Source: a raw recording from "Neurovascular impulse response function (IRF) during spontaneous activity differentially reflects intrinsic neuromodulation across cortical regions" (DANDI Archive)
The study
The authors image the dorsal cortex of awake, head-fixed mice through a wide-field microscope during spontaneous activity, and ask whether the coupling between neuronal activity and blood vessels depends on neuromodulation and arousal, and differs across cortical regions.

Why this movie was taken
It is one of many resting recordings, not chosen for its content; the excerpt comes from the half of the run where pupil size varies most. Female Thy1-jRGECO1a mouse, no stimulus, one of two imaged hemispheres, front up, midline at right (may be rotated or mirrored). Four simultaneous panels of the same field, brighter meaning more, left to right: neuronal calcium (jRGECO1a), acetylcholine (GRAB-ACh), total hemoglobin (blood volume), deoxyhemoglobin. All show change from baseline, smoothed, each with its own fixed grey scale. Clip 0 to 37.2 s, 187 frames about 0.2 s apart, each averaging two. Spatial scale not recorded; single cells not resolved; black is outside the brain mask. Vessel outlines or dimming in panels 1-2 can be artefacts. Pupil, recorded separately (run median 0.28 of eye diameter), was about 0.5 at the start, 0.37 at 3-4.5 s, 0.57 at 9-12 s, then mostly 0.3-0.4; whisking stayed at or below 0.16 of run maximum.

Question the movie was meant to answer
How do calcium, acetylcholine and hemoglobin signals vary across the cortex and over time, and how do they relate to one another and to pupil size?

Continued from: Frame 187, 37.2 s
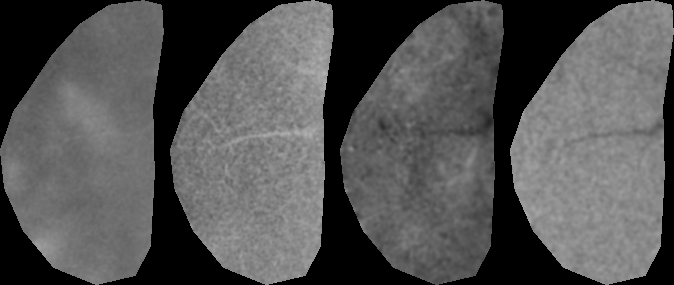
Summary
Pyramidal neurons show regional patches of firing riding on rises and falls that the whole hemisphere shares. Their activity can dilate arterioles, whose inflow dilutes deoxyhemoglobin in tissue and then in veins. Early in the clip this chain was clear. Central calcium was high at 0 s and collapsed by 2.4 s, with blood volume following about half a second later. A reactivation from 4.0 s peaked at 4.6 s and brought a blood peak at 5.6-6.0 s, the burst filling central cortex at 6.8-7.0 s preceded another near 7.6 s, and posterior firing at 8.0 s preceded posterior filling from 8.6-9.0 s.

Calcium peaked at 8.4 and 9.2 s and fell by 10.2 s while the pupil was still wide. Afterwards firing was weaker and shifted among margin, frontal-central, posterolateral and medial populations, and blood volume followed it less reliably. Deoxyhemoglobin swung repeatedly, rising as firing lapsed. Central blood volume was low at 29.8 s, after a silence, and at 33.2 s, just after a strong burst. The clip ends with a probable washout.

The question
The movie answers this partly. Calcium is fast; the hemisphere-wide component makes up about three quarters of its variance before 12 s and about half later. Blood volume is smoother and follows it by about 0.4-0.8 s, with peaks up to a second apart. This coupling is regional: over the clip it is strong in central, posteromedial and posterior cortex (r about 0.8-0.9) and nearly absent in frontal cortex and at the lateral edge (about 0.1). A second run of this mouse and one of another mouse also show weak frontal coupling, and motor cortex gains less oxygenated blood than sensory cortex in other work [PMC11792086]. Frontal firing was also weak, so poor signal may contribute.

The pupil follows the cortex: calcium and acetylcholine correlate with pupil about 1 s later (r about 0.8, about 0.5 after 12 s), a delay close to that reported for cholinergic and noradrenergic axons [PMC5105162]. Their fall behind a wide pupil therefore does not contradict an arousal link. One large dilation dominates this result.

Acetylcholine is the most diffuse neural signal, but mirrors deoxyhemoglobin without delay (r about -0.9), and its vein streak reverses with it (29.8 versus 37.2 s), so contamination is probably substantial. Another mouse lacks this mirror. Some falls (23.6, 29.2 s) preceded most of the deoxyhemoglobin rise, leaving release possible. Burst size, movement and vascular state changed with arousal, so arousal's own effect on coupling cannot be isolated.

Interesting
1. The lateral tributary becomes low in deoxyhemoglobin before the main vein (25.6 before 26.2 s, 31.6-31.8 before 32.2 s), and the main vein's lateral stretch loses that state before its medial end (11.0, 33.2 s). Changes in blood oxygenation may travel downstream. Moderately sure; an artery beside the tributary, or movement, could alter its contrast. Test with motion-corrected line-scan flow and venous oxygen measurements.

2. Deoxyhemoglobin peaks near 16.4, 19.8, 24.8, 30.4 and 34.6 s, roughly 3-6 s apart, each time during low hemisphere-wide calcium and acetylcholine. Slow arousal fluctuations may set firing and inflow together; global blood fluctuations track the pupil in other work [PMC4922613]. A vascular oscillation is the alternative. Fairly sure of the pairing, unsure of the cause: few cycles, and residual hemoglobin could dim both fluorescent sensors. Test with spectra of whole runs, brain-motion and breathing records, and arteriole diameter imaging.

3. A frontal-central population alternates between firing (22.4, 28.0, 32.6, 36.4 s) and silence (23.6, 29.2, 34.0 s), refiring as an elongated band at 37.2 s. It follows the hemisphere mean (r about 0.9) at about twice its amplitude, so it may be a sensorimotor node that amplifies a shared drive, more than an independent alternator. Fairly sure of the recurrence, unsure of the mechanism. Test by atlas registration, interneuron imaging and local optogenetic silencing, with body-movement tracking.

